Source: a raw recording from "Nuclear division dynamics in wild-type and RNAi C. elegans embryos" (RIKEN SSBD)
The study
A collection of 3D time-lapse recordings of early C. elegans embryos, either wild type (N2) or with one gene silenced by RNAi, made to measure nuclear division dynamics.

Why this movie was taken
It is one recording of the collection, an embryo after RNAi of par-2 (F58B6.3); another par-2 RNAi embryo and several wild-type embryos are in the same set. It was not chosen for what it shows and may be uneventful. Imaging is label-free DIC, so there is no fluorescent marker and grey levels report optical relief, not a molecule. Six panels (three across, two down) show six focal planes of the same embryo in reading order, 3.5 µm apart, so a nucleus can pass from one panel to the next and material between planes may be missed. Scale 0.158 µm per pixel. 180 frames, 40 s apart, from 0 to 119.3 min; time since fertilisation is not recorded. Anterior is not marked. Each frame was shrunk and divided by its median brightness, so overall brightness cannot be compared over time. 22 frames are missing and appear black; these are gaps, not events.

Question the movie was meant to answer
When and where do nuclei divide, and how do cells divide and become arranged, in an early embryo after par-2 RNAi?

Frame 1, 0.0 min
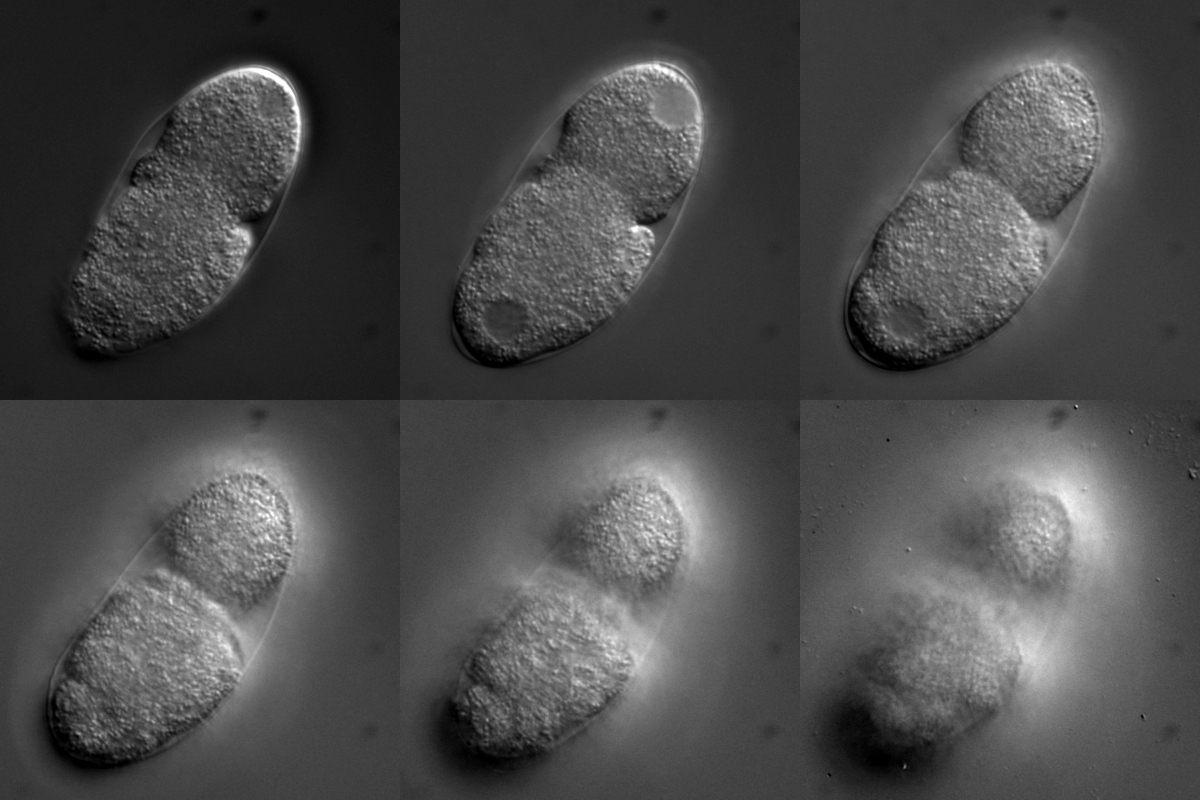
A newly fertilised C. elegans embryo is a single cell in a rigid eggshell, and its cortical PAR proteins set the head-tail axis. Normally the sperm centrosome triggers actomyosin flow toward the anterior. PAR-3, PAR-6 and PKC-3 move with it, while PAR-2 occupies the posterior cortex and keeps them out. This polarity displaces the first spindle posteriorly, giving a larger AB and a smaller P1, and makes AB divide before P1 with a differently oriented spindle. In other work, losing PAR-2 lets the anterior PARs spread, so the daughters become more equal and synchronous. The recording tests this through the timing and position of nuclei and cleavages.

The embryo is most likely still one cell, at pseudocleavage. Two smooth, granule-free nuclei, about 6 µm across, lie at opposite ends, as egg and sperm pronuclei do before migrating together. Actomyosin has pinched the cell deeply into a smaller and a larger lobe, with cortical bulges beside the furrow. Granular cytoplasm seems continuous across the waist in the first planes, although the deeper planes show lobes that look separate. A just-completed first division is therefore not excluded; furrow relaxation and pronuclear meeting would settle it. I cannot yet assign anterior.

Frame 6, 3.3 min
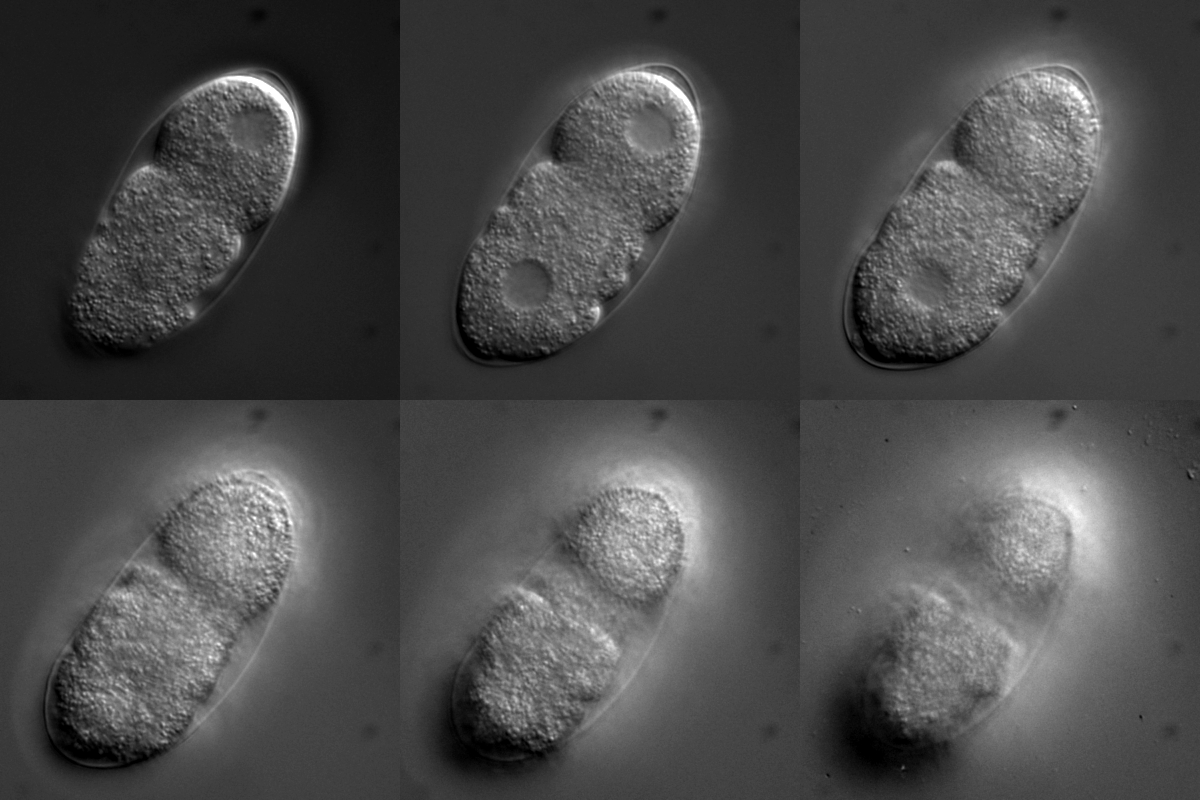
The two nuclei now travel toward each other, which strengthens the one-cell reading: these are probably egg and sperm pronuclei beginning to migrate. The nucleus in the larger lobe has moved about 6 µm from its pole, mostly after the first minute or so, and the other about 5 µm; both look slightly larger and sharper. In other one-cell embryos, dynein draws the egg pronucleus along microtubules from the sperm centrosomes, while import swells both nuclei.

Actomyosin is still contracting the cortex. Granular cytoplasm crosses the waist more clearly, even at mid-depth, so the furrow has not separated two cells. Bulges appear and flatten within a minute or two on the larger lobe, with the latest nearer its pole, while the smaller lobe stays smoother. Wild-type zygotes ruffle anteriorly and smooth posteriorly, so the larger lobe is tentatively anterior. That fits early flow still breaking symmetry despite reduced PAR-2, though cortical PARs are not visible here.

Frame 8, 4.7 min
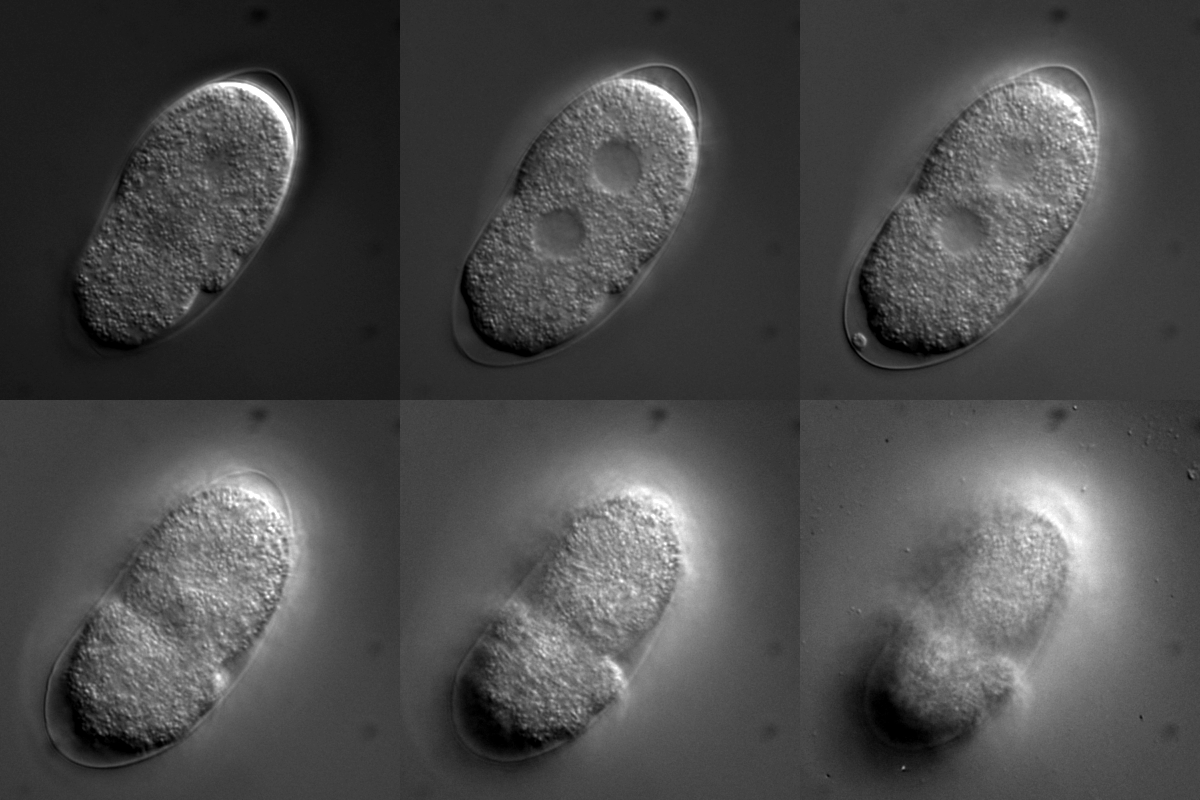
The two pronuclei are now in the fast phase of migration: their centres close from about 32 to 14 µm, with 11 µm of that approach in the last 40 s. That coordinated convergence, with granular cytoplasm filling the space between them, all but rules out two separate daughter cells. Probably dynein is drawing the egg pronucleus along sperm-aster microtubules while the aster centres its own nucleus. Both travel comparable distances, toward mid-cell; wild-type pronuclei usually meet nearer the posterior, but they have not met yet.

The pseudocleavage furrow relaxes in the upper planes, while its deeper remnant shifts toward the previously larger lobe, so the smooth lobe now takes up more of the cell. This would fit anterior-directed actomyosin flow, even with PAR-2 depleted. The cell also draws back from the shell at both poles. A roughly 2 µm round body is visible in the gap beside the putative anterior pole, possibly a polar body; if so, it supports that assignment.

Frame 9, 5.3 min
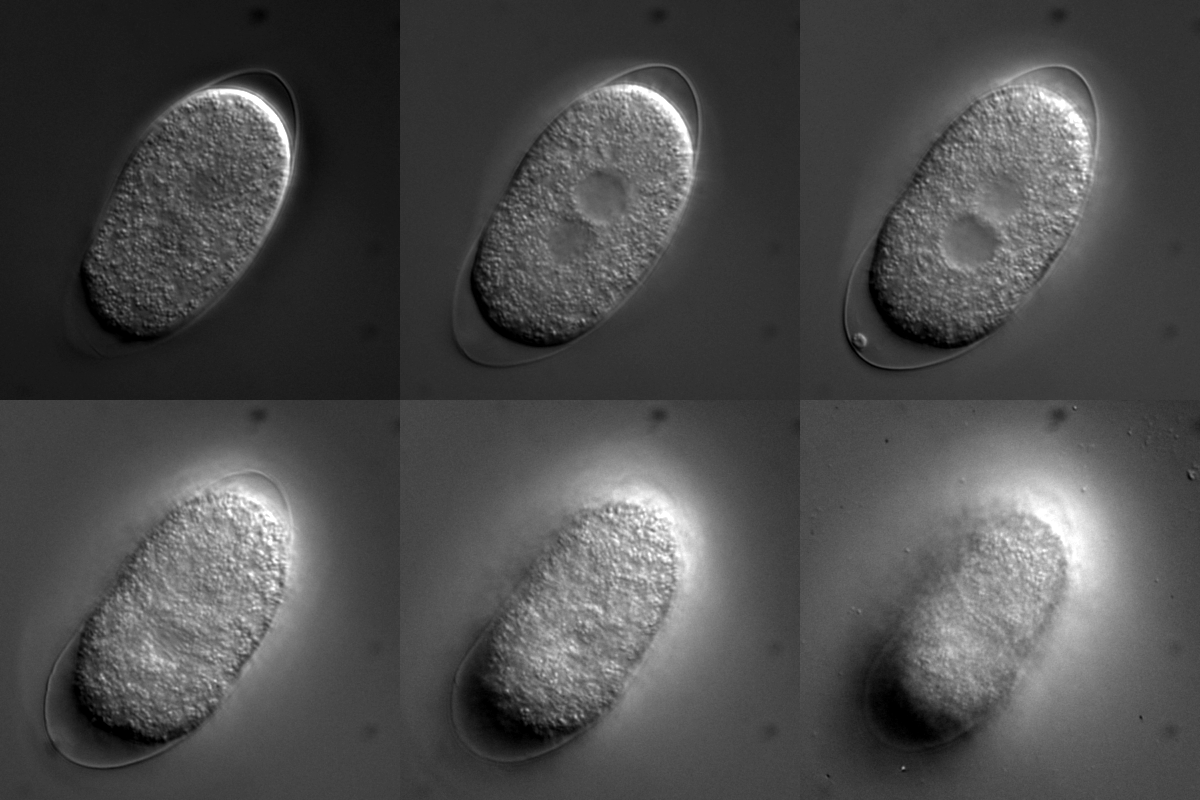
The pronuclei have now essentially met, and the one-cell reading is settled. Their centres are about 9 µm apart, little more than one nuclear diameter, at different depths, so contact is probable but not certain. The putative sperm pronucleus moved about 5 µm, as in the previous interval, while its partner slowed to about 2 µm. Dynein probably still pulls along the sperm asters, but part of this shift may come from the whole cell rounding up. An egg pronucleus usually does most of the travelling, so this slightly weakens my anterior assignment. They meet almost exactly at mid-cell, whereas wild-type pronuclei meet posteriorly and then centre. Early centring of the sperm asters, or altered cortical pulling after PAR-2 loss, could explain that.

Meanwhile the pseudocleavage furrow has disappeared within 40 s, even in the deeper planes, leaving a smooth oval. Actomyosin contraction has probably subsided at the furrow, as it normally does near pronuclear meeting. The cell has also rounded farther from the shell, especially at the putative anterior.

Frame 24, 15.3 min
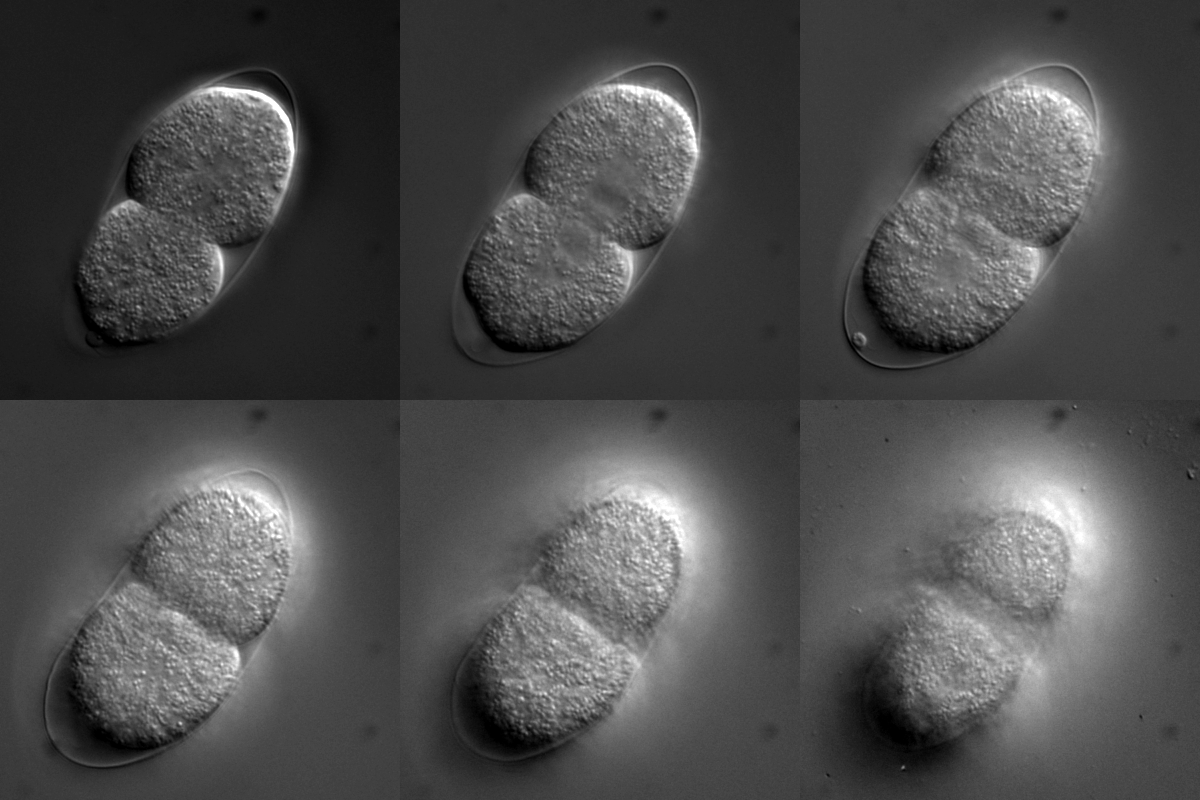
The zygote has completed its first mitosis and split into two nearly equal cells. By 6.7 min the pronuclei press together across a flattened interface, and at 8.7 min the pair still lies near mid-cell. By 10.7 min their sharp outlines have dissolved into a faint granule-poor zone, so the envelopes probably broke down after 8.7 min, letting microtubules capture both parental chromosome sets. Clear centres roughly 15 µm apart along the cell at 14.0 min are probably the poles of an elongating spindle, tilted slightly in depth; separated daughters follow by 15.3 min.

The actomyosin ring cut near the middle. One daughter looks larger in the upper planes and the other in the deeper ones, so the division plane is probably tilted and the volumes similar. This fits balanced cortical pulling after anterior PARs spread, as in other PAR-2-depleted embryos. Small smooth areas flank the new boundary about 8-10 µm apart, probably reforming nuclei. A second small body now touches the putative anterior cell's free end. Two such bodies at one pole are probably the polar bodies, which makes the anterior assignment firmer, although it now predicts little about size; division timing and spindle orientation will test polarity better.

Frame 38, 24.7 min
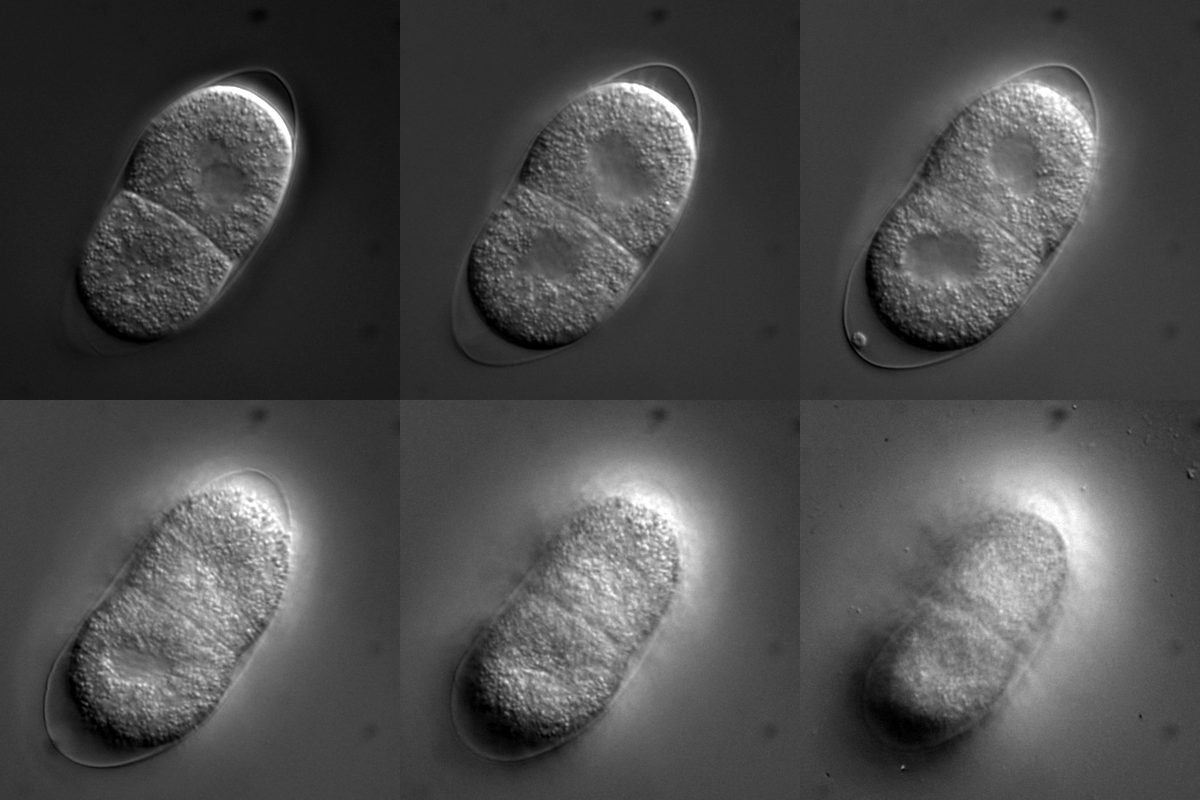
Both daughters have gone through their second interphase and are probably now in prophase, at nearly the same stage. After 15.3 min each nuclear envelope reforms and the nucleus swells from a small smooth patch to about 8 by 12 µm, as import and DNA replication would require. The nuclei sit near the shared boundary until about 21.3 min, with centres roughly 12-14 µm apart, then reach about 18 µm apart by 24.7 min, nearer their cell centres. Dynein acting on the duplicated centrosomes and microtubules probably centres them.

Meanwhile the cells relax from rounded lobes: the cleft closes mostly between 20.0 and 24.7 min, leaving one thin, straight interface. Lower cortical tension and adhesion could both contribute.

Both nuclei are now elongated, and the putative anterior one has ragged edges, perhaps because centrosomes flank them or an envelope is beginning to break down. Near-synchrony fits PAR-2 loss, but wild-type AB leads P1 by only about two minutes (PMC7859328), so envelope breakdown and spindle axes are the real test.

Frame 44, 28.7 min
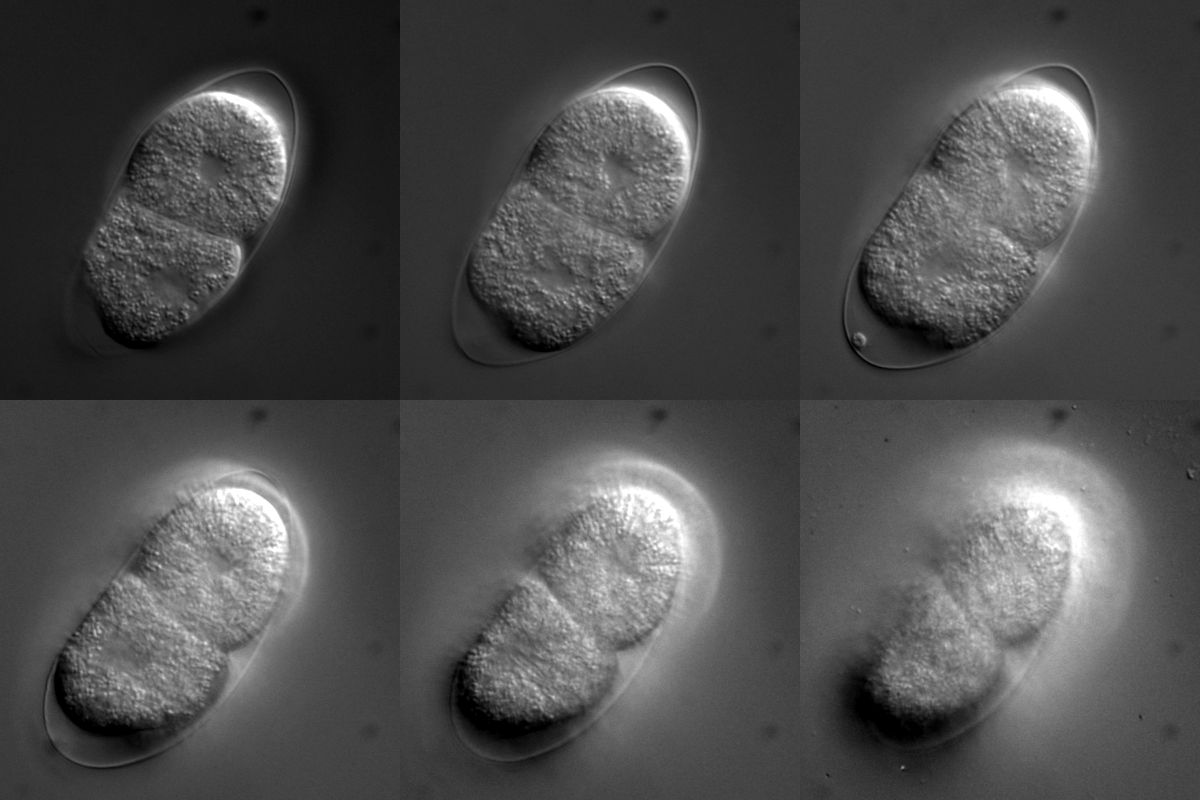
Both cells have entered mitosis almost together, and by the end they are probably in anaphase. The smooth nuclear zones shrink and lose their borders between 26.0 and 27.3 min, as expected when the envelopes break down. The putative posterior nucleus fades slightly first, so the ragged outline I noted in its partner did not predict a clear lead. The lag seems about a minute or less, favouring PAR-2 loss, although gradual fading limits this estimate.

By 28.7 min granules form radial rows around small clear centres, probably aligned by astral microtubules. In the putative posterior cell, such centres appear in both upper and deep planes, suggesting spindle poles roughly 14 µm apart in depth and a transverse spindle. A wild-type P1 spindle would usually lie lengthwise, but the spindles are not resolved.

Actomyosin tension probably rises in both cells, which round up and reopen their cleft from 28.0 min. A dent at the putative anterior cell's free end may be an early furrow.

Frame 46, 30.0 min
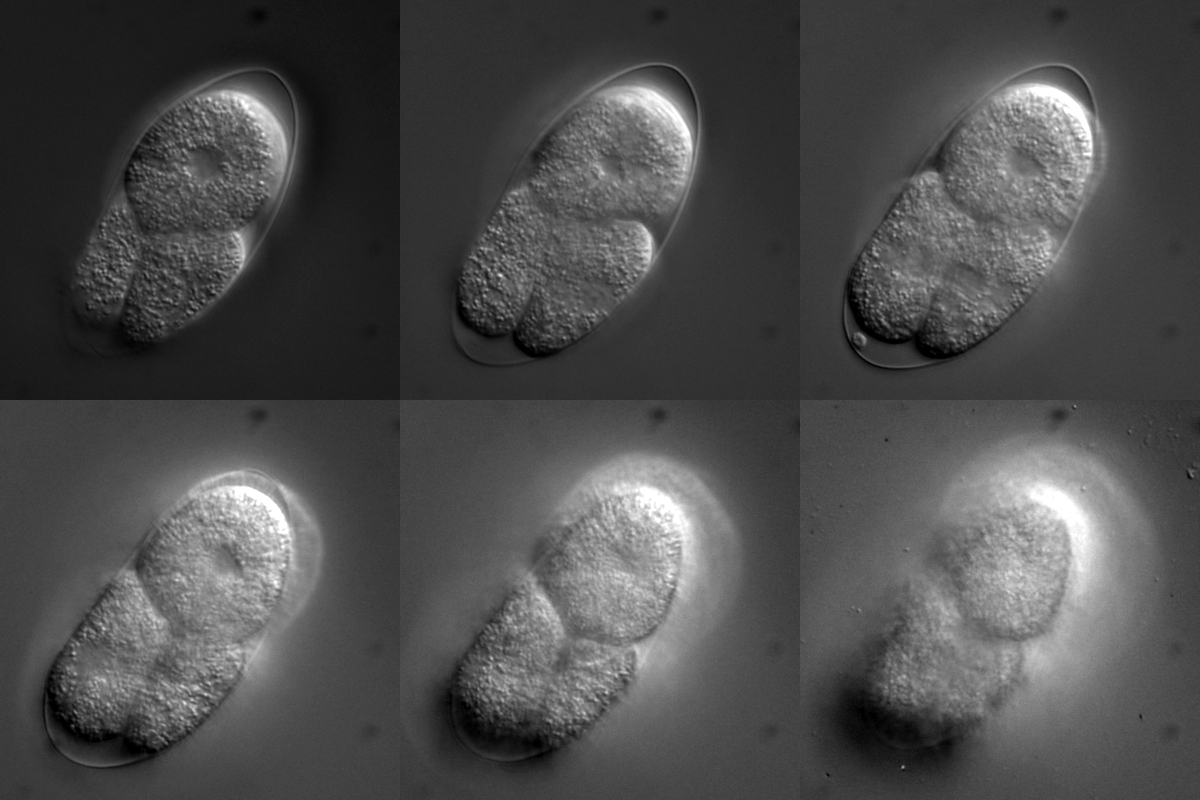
The putative anterior cell is now in cytokinesis, and it divides as wild-type AB would. Its actomyosin ring turns the dent at the free end into a clear notch by 29.3 min. By 30.0 min the cleft runs lengthwise, splitting the cell into two side-by-side halves in the shallowest plane; in the middle planes granular cytoplasm still bridges them. The ring is therefore closing unevenly, and the spindle behind it was probably transverse. The other cell bulges between the two halves, likely because they yield as they round up.

The putative posterior cell shows no furrow in outline. Smooth centres persist in its upper and middle planes, and radial granule rows remain deeper, consistent with spindle poles stacked in depth. Its furrow would then lie nearly parallel to the focal planes and could be hidden, so I cannot say whether it lags. Two transverse spindles, at right angles to each other, would fit PAR-2 loss, in which the posterior spindle often fails to rotate lengthwise; separated daughter nuclei should decide this.

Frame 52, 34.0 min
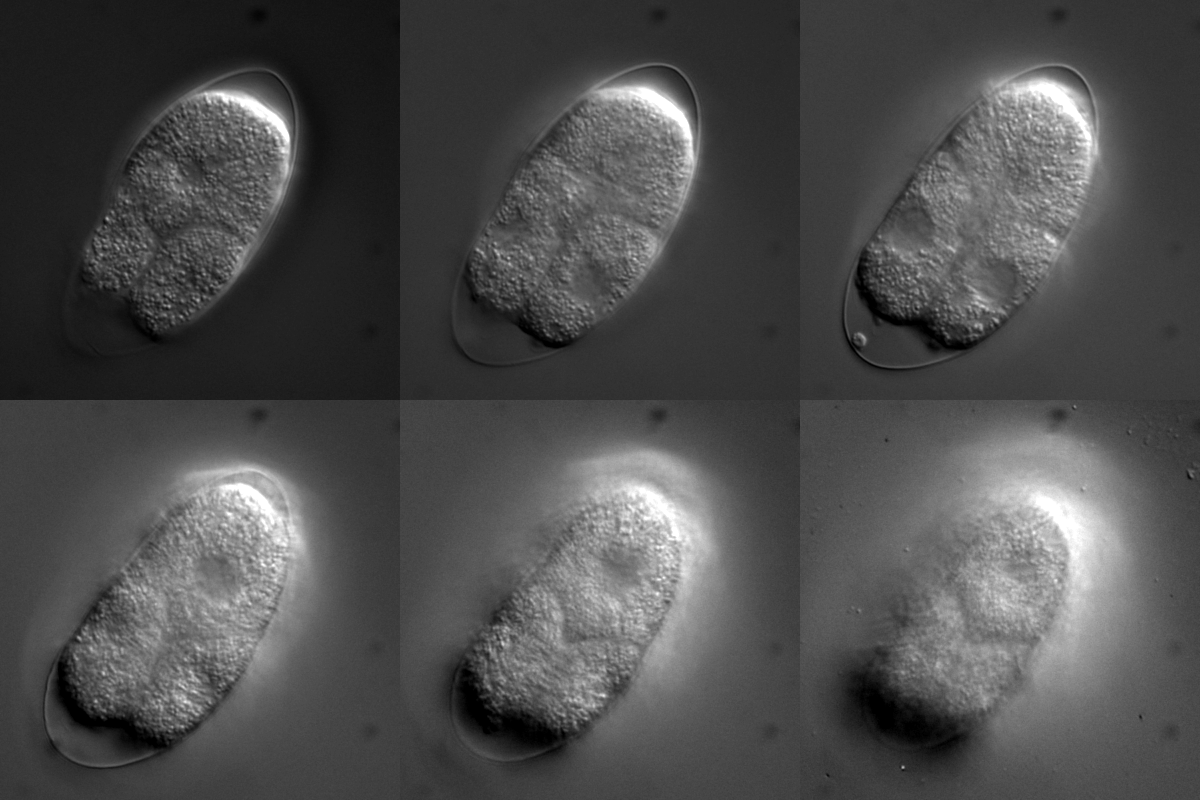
The embryo is reaching the four-cell stage, with nuclei reforming almost together at both ends. Between 30.7 and 32.0 min the cleft between the putative anterior daughters extends through the middle planes, where granules had bridged them. A smooth nucleus appears in one daughter by 31.3 min and in both by 32.0 min, then both enlarge, probably by import. They lie side by side, confirming a transverse division.

The putative posterior cell has probably separated its chromosomes in depth. Smooth zones persist in the shallowest and the fourth and fifth planes while granules fill those between; by 34.0 min the shallow zone lies nearer the side and anterior daughters. That places two probable nuclei about 12-15 µm apart along a tilted but mostly transverse axis. Its furrow is still not resolved, so complete cytokinesis is inferred. Near-synchrony and perpendicular transverse divisions support PAR-2 loss.

By 34.0 min the rounded cells flatten together and their clefts close, probably through lower cortical tension and adhesion.

